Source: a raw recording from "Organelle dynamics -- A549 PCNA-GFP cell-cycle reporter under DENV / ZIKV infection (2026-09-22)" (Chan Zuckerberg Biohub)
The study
Live A549 human lung adenocarcinoma cells, endogenously tagged with PCNA-GFP (a reporter of S-phase DNA replication foci), were left uninfected or infected with Dengue or Zika virus at MOI 5. They were seeded at 70,000 cells per well and imaged in 3D on the mantis label-free and light-sheet microscope.

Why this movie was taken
It is one of 28 fields of the Zika condition (well C4), in a collection that also has 28 uninfected (C2) and 28 Dengue (C3) fields, so that the cell-cycle reporter can be followed with and without infection. Nobody chose this field for what it shows. Left: PCNA fluorescence in white, a projection that may not span the cells' whole depth, reduced in size, gamma 0.55; the brightest parts can saturate. Right: label-free phase of the same field, one plane. 0.227 µm per pixel; 91 frames, 30 min apart, from 3 h to 48 h after infection. Virus was added before filming. No channel reports which cells are infected. Bleaching, drift and focus are uncorrected. Fields of one well can overlap and are not independent replicates.

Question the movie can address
How do the PCNA signal, its pattern in the cells, and cell number, shape and division behave over time in a Zika-exposed well, and does anything change?

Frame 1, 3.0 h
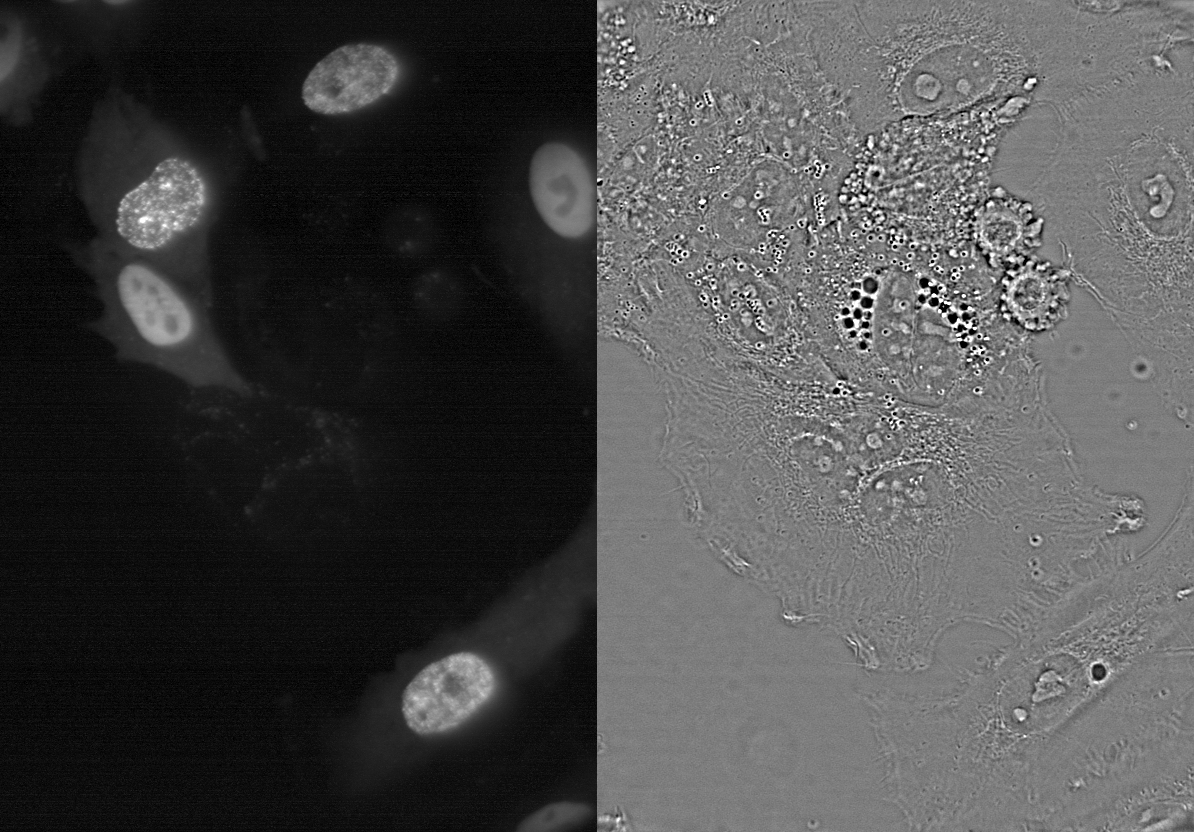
A549 lung carcinoma cells are cycling here while the first hours of a possible Zika infection unfold. PCNA is the sliding clamp that holds DNA polymerase on its template, so it gathers into foci where DNA is being copied and spreads through the nucleoplasm, excluded from nucleoli, in G1 and G2. Zika copies its RNA on ER membranes in the cytoplasm, so any effect on these foci would be indirect, through host cell-cycle control, stress or cell death.

The cells are unsynchronised. In the upper-left pair, one nucleus is packed with bright foci and a few larger clusters, so it is in S phase, probably mid to late. Its neighbour is smooth with dark nucleoli, so it is in G1 or G2, which one frame cannot separate. Two other nuclei are granular, consistent with S phase, and the one at the right edge is smooth.

Several spread cells in the centre have clear nuclei and nucleoli in phase but almost no nuclear PCNA; they may lack the tag or express little. Their faint cytoplasmic specks are probably autofluorescence. Two nuclei pressed together, apparently with a border between them, are flanked by large droplets, likely lipid, probably in two neighbouring cells. Two small, touching, beaded round bodies of equal size beside them could be daughters just out of mitosis or dying cells; one frame cannot tell. At 3 h, none of this can be attributed to the virus.

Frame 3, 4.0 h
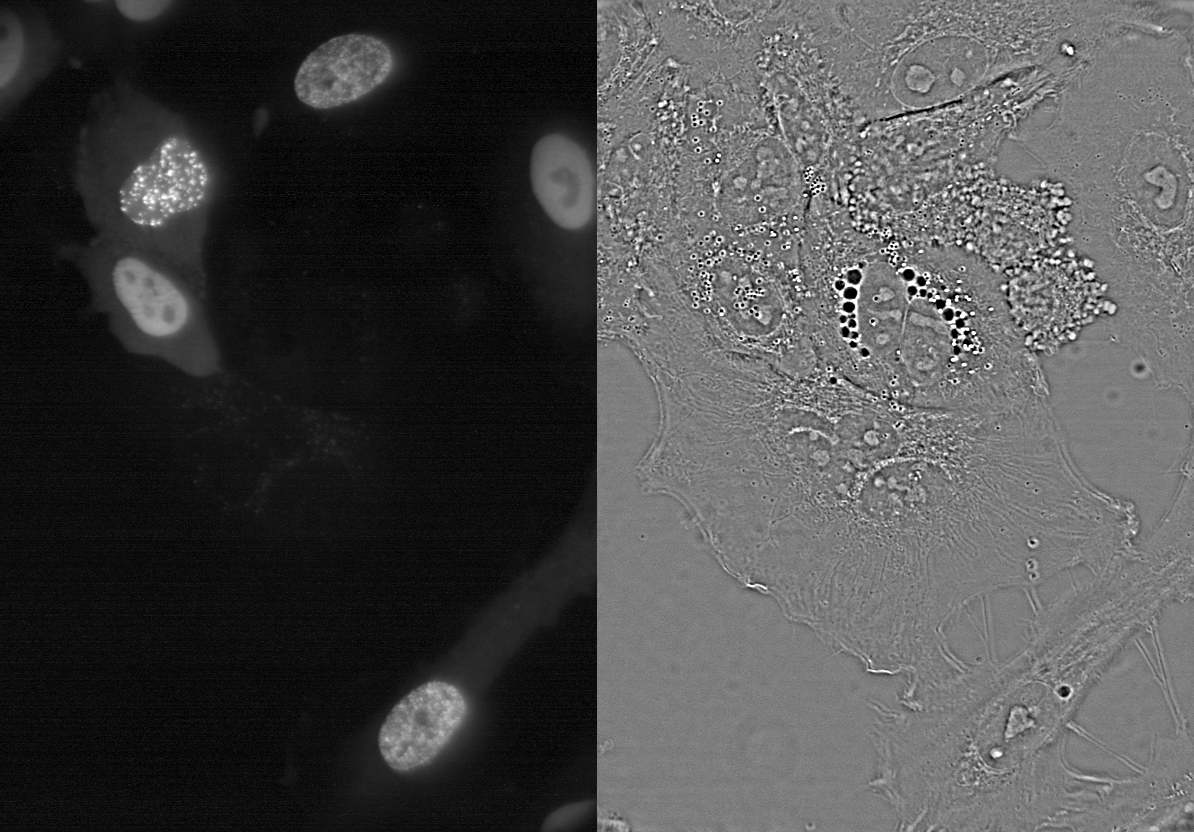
The brightest S-phase cell is moving into a later part of its replication programme. Over this hour its PCNA shifts from many fine foci on a bright nucleoplasm to fewer, larger, brighter foci on a darker one, as clamps concentrate on late-replicating domains, probably heterochromatin. Stalled replication could also change foci, but this ordered shift fits normal progression. Its smooth neighbour is unchanged, and the two granular nuclei keep their fine texture, consistent with ongoing S phase.

The two beaded round bodies flatten and spread side by side into granular cells, which argues against death. Their matching size and timing suggest daughters re-spreading after mitosis, though the division was not filmed and late reattachment is possible. Their faint PCNA resembles that of the other dim cells.

The lower S-phase cell narrows and its nucleus shifts away, leaving thin retraction fibres at its margins, so it migrates while replicating. Nothing here points to a viral effect.

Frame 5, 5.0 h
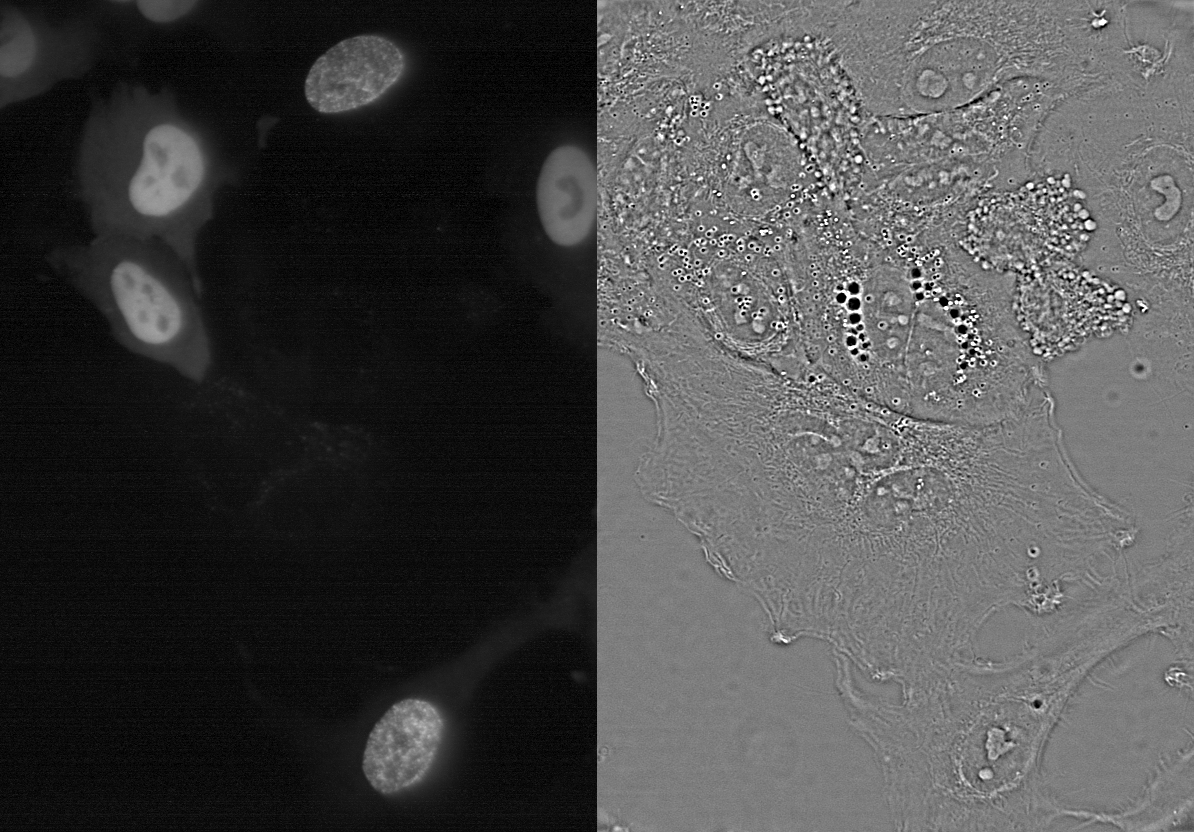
The brightest replicating cell has finished S phase and entered G2. By 4.5 h its large late foci are gone and PCNA is smooth around dark nucleoli, as expected when clamps are unloaded from finished DNA. Focus loss is unlikely, since its nucleoli are sharp. Completing S phase argues against a replication block in this cell, though its infection status is unknown. Its neighbour stays smooth, and the two granular nuclei are still replicating, with no clear change of stage.

The two beaded bodies remain flattened side by side, their edges still studded with bright beads, and a third cell in the upper cluster has narrowed and become beaded too. Blebbing is common while cells leave mitosis and rebuild adhesions, so slow re-spreading of daughters still fits; poor attachment or early damage are possible, and none shows clear nuclear PCNA.

The lower S-phase cell loses most of its retraction fibres and its extension narrows, leaving a smooth concave margin that suggests contractile tension between adhesions.

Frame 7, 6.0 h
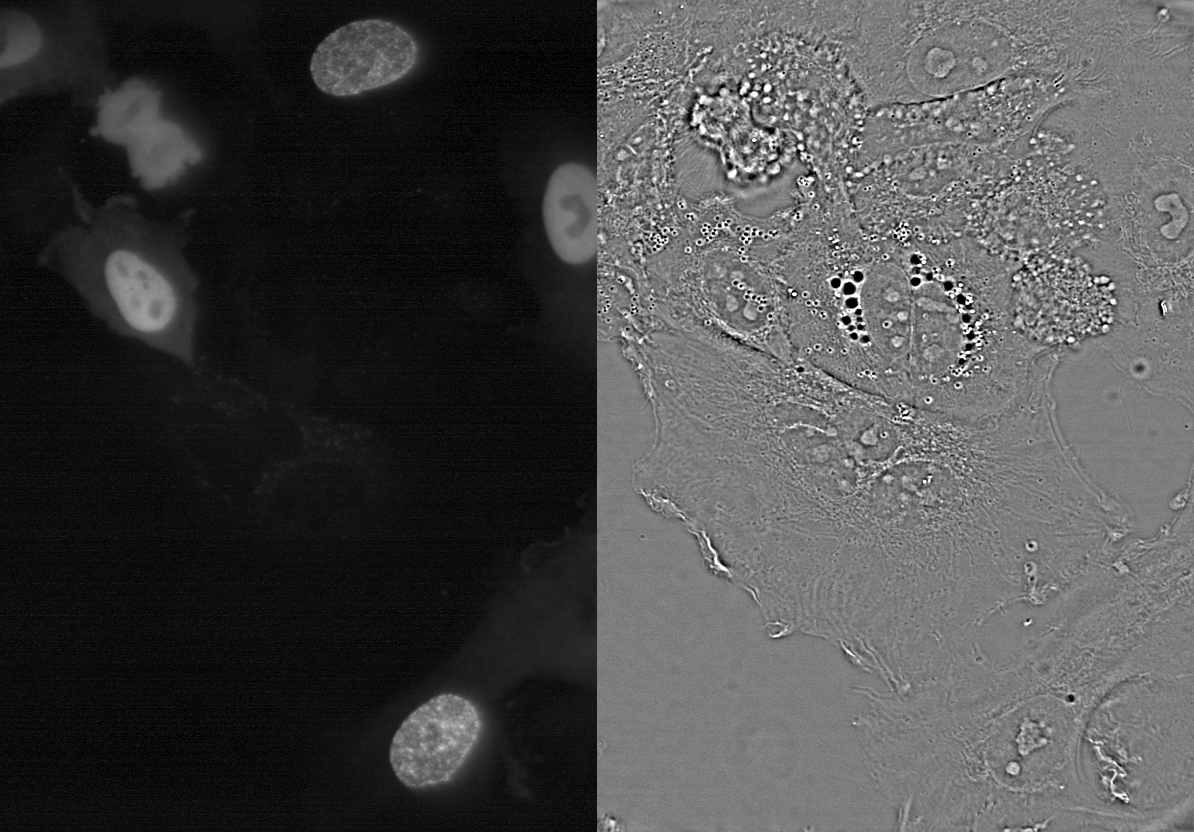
The cell that finished replicating near 4.5 h has gone through mitosis, so its even PCNA at 5.0 h was G2, lasting only about 1.5 h. At 5.5 h its nucleus is still bright and bounded, but it is indented and its nucleoli are less distinct, probably prophase. By 6.0 h the envelope barrier is gone. PCNA fills a contracted, peanut-shaped cell, a darker area in each lobe probably marks segregated chromosomes that exclude it, and the furrow and blebbing poles place the cell in late anaphase or cytokinesis. Dilution of nuclear PCNA explains the dimming. This cell divides, though its infection status is unknown. Its lower neighbour, smooth since 3 h, stays smooth and ruffles toward the vacated space.

The two granular nuclei are still in S phase; the lower one's foci look somewhat more distinct, and its narrow extension broadens into a sheet, so that contraction was temporary. One beaded body flattens again while the other stays compact, favouring unequal re-spreading over committed death.

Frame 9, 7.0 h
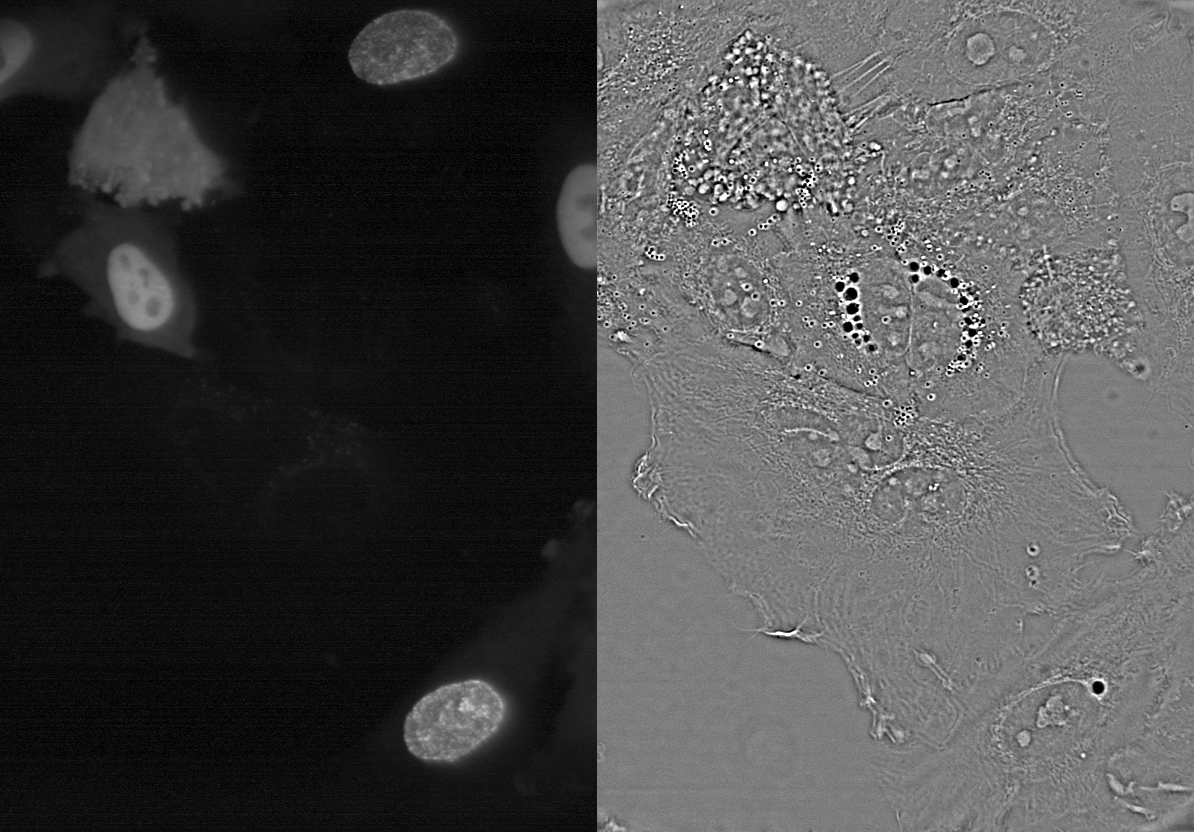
The dividing cell is leaving mitosis: its two furrowed lobes re-spread within half an hour into broad, blebbing masses that meet at a clear seam at 6.5 h, as expected for two daughters still lying side by side. By 7.0 h they are hard to separate in the PCNA signal, which remains diffuse, without two clear daughter nuclei. In other cells, rebuilt nuclei usually re-import PCNA soon after anaphase, so import may be incomplete, or thick overlying cytoplasm may hide the nuclei.

The beaded surface of this re-spreading mass resembles that of the two earlier beaded bodies, which supports the daughter-cell reading of that pair. One has now flattened almost into the sheet and the other is broadening, against committed death.

The lower replicating nucleus gains a larger PCNA cluster and a more marked rim, suggesting a move toward mid S phase. The upper one remains granular, also with some rim signal. The smooth neighbour is unchanged. Replication continues, with no identifiable viral effect.

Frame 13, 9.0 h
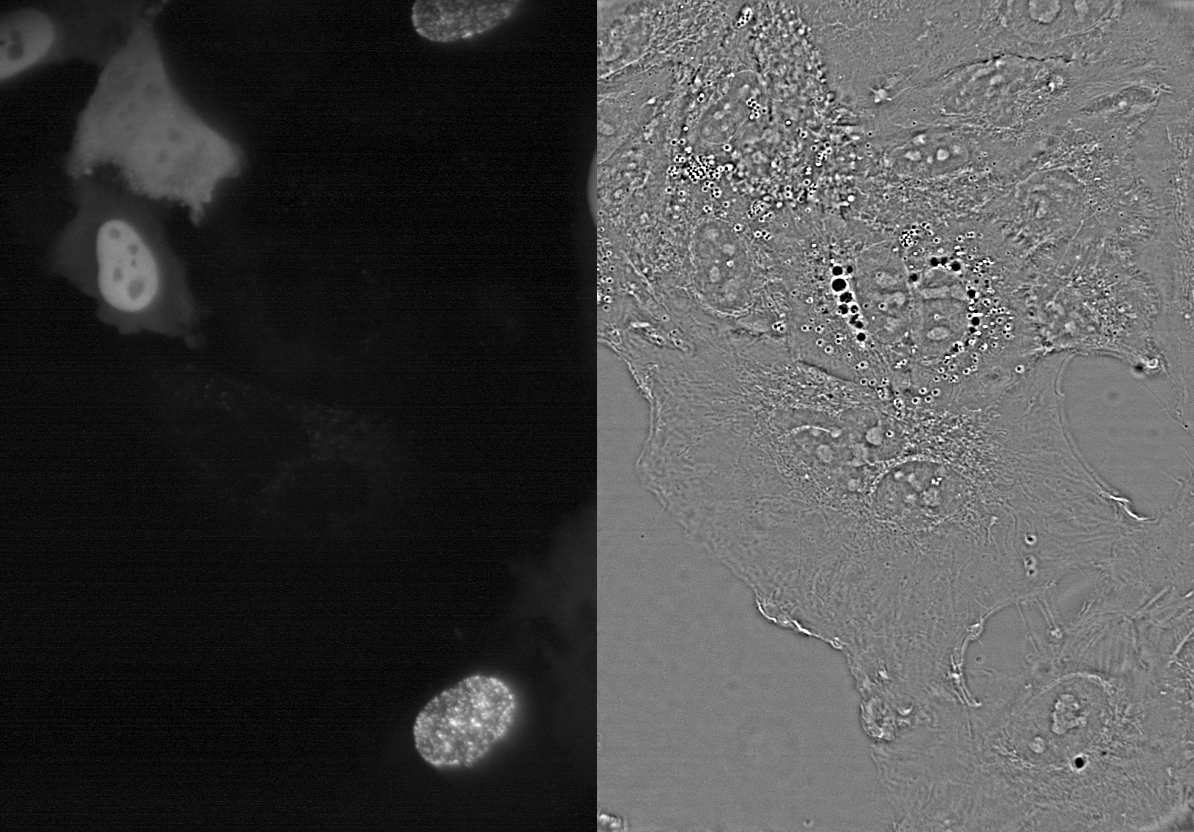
The lower replicating cell is advancing from mid toward late S phase. Its PCNA rim strengthens from 7.5 to 8.5 h, consistent with replication of peripheral chromatin, then larger foci stand out on a darker nucleoplasm by 9.0 h, so clamps are still being redistributed rather than frozen. The upper replicating cell also shows more distinct foci, but is leaving the field.

The pair formed by the 6 h division has flattened and lost many blebs, and both daughters have rebuilt nuclei: from about 7.5 to 8.0 h phase shows two nuclear areas with nucleoli, and two sets of small dark nucleolar voids stand out in the PCNA signal. Yet PCNA stays about as strong in the cytoplasm as in those nuclei three hours after envelope breakdown, so re-import is slow; with the daughters still touching, their border is faint. Nothing shows that Zika causes this.

The remaining beaded body spreads and reveals nucleolus-like structures, favouring recovery over death. Below, the large cell and its replicating neighbour partly lose contact, opening a gap spanned by thin fibres.

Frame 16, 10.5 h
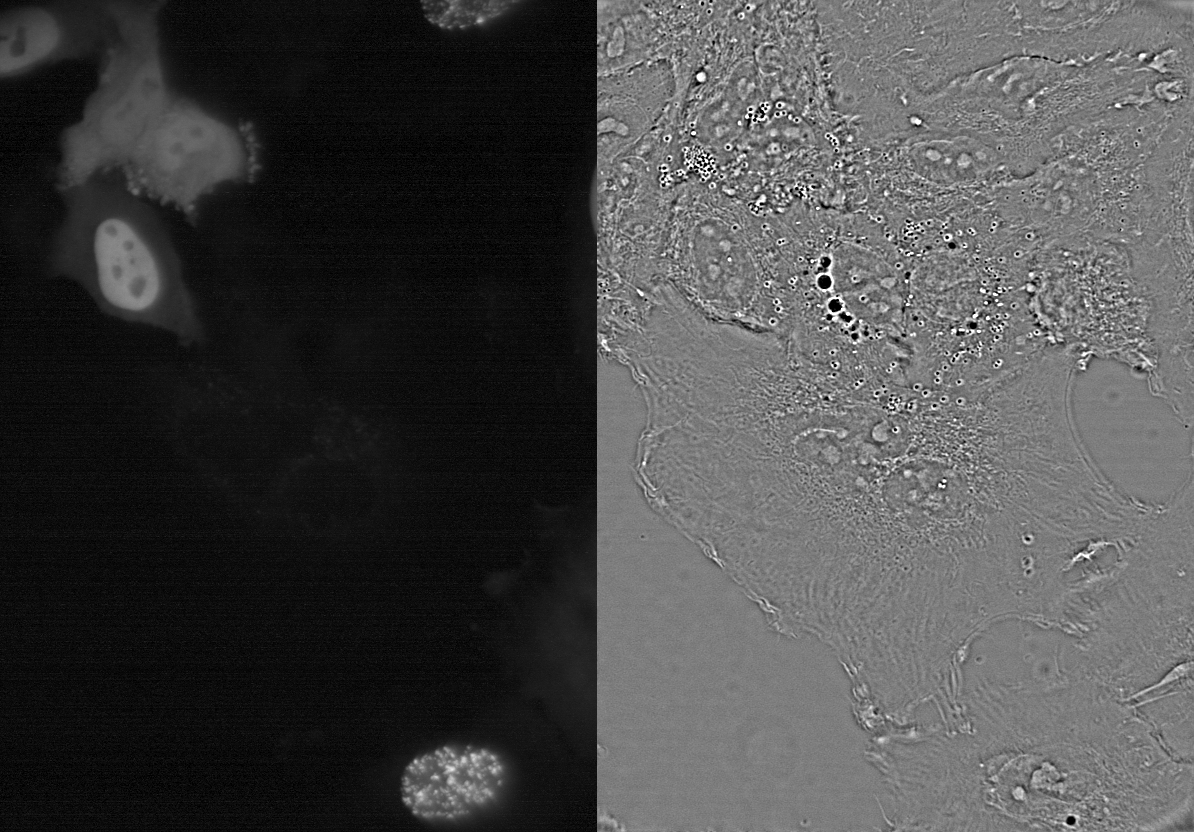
The two daughters of the 6 h division become separately readable. By 9.5 to 10.0 h a dimmer lobe and a brighter, more compact one meet at a border, and by 10.5 h each has a faint rounded nucleus with dark nucleolar spots that matches a nucleus in phase. PCNA is still abundant in the cytoplasm, with at most weak nuclear enrichment, so slow re-import persists. The brighter daughter blebs at its free edge.

The lower replicating cell goes deeper into late S: by 10.5 h its foci are fewer and coarser on a darker nucleoplasm, while the nucleus turns and moves away. The remaining smooth nucleus is unchanged.

A weakly PCNA-positive neighbour raises a ruffle beside the large spread cell from 10.0 h, probably actin-driven protrusion. The recovering beaded cell roughens again, suggesting another reversible contraction. None of this identifies a Zika effect.

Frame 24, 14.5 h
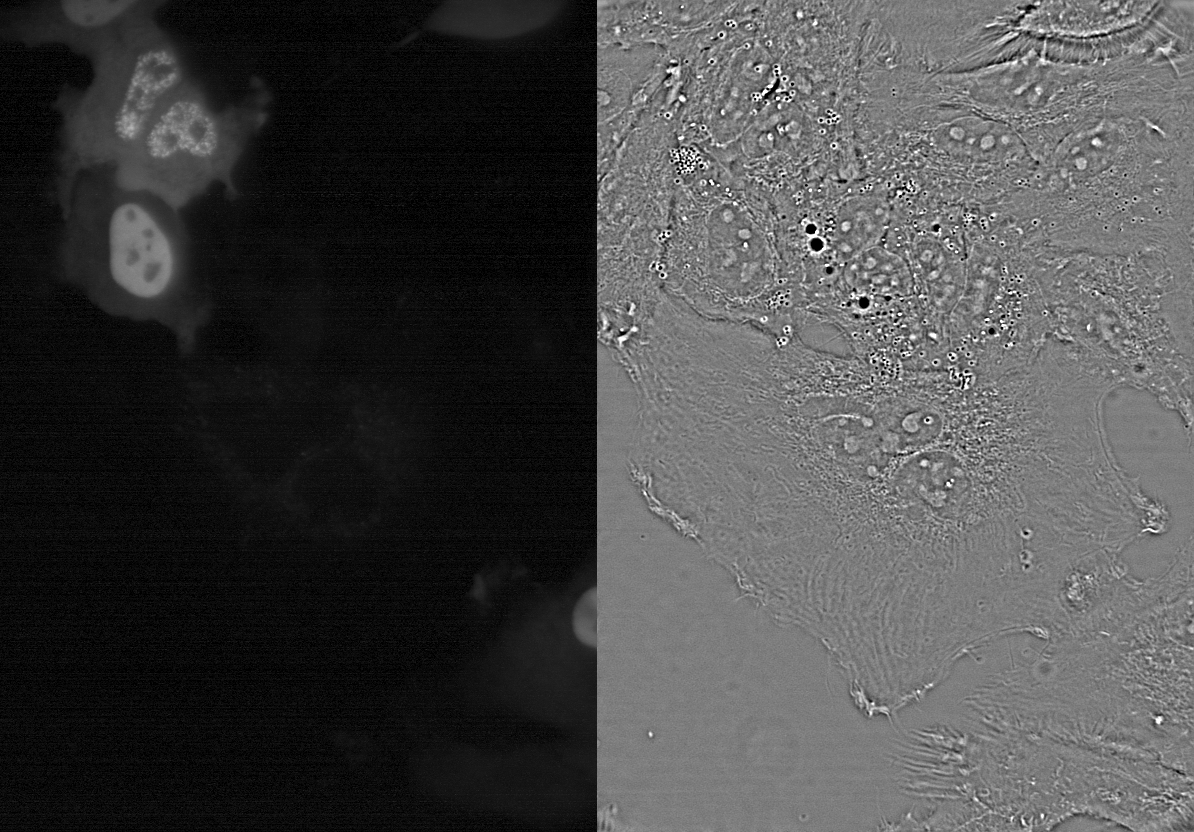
Replication begins anew in the daughters of the cell that divided near 6 h. The brighter daughter's nucleus first loads PCNA into foci at 11.0 h, about 5 h after mitosis, and the dimmer one's only at 14.5 h. A lag of 3.5 h fits separate cells, since nuclei sharing cytoplasm usually replicate in step. Cytoplasmic PCNA stays high, so slow import still supplies enough clamp for loading. DNA repair foci are a less likely alternative.

Both older replicating cells finish S phase: the lower one's foci give way to smooth PCNA by 11.5 h and the upper one's by 12.0 h, and the lower then leaves the field. At 14.5 h the upper cell contracts over dense retraction fibres with diffuse PCNA, consistent with mitosis after about 2.5 h of G2.

The two droplet-carrying neighbours round one after the other. The right one is a sphere on radial fibres at 11.0 h and has re-spread as a granular, beaded sheet by 11.5 h. By then the left one has rounded with its droplets inside, and at 12.0 h it is two beaded bodies, each carrying large droplets, so its lipid is shared between daughters. They flatten by 12.5 h. This strengthens the post-mitotic reading of beaded pairs.

The remaining smooth nucleus stays in G1 or a long G2. Cycling continues, without an identifiable Zika effect.

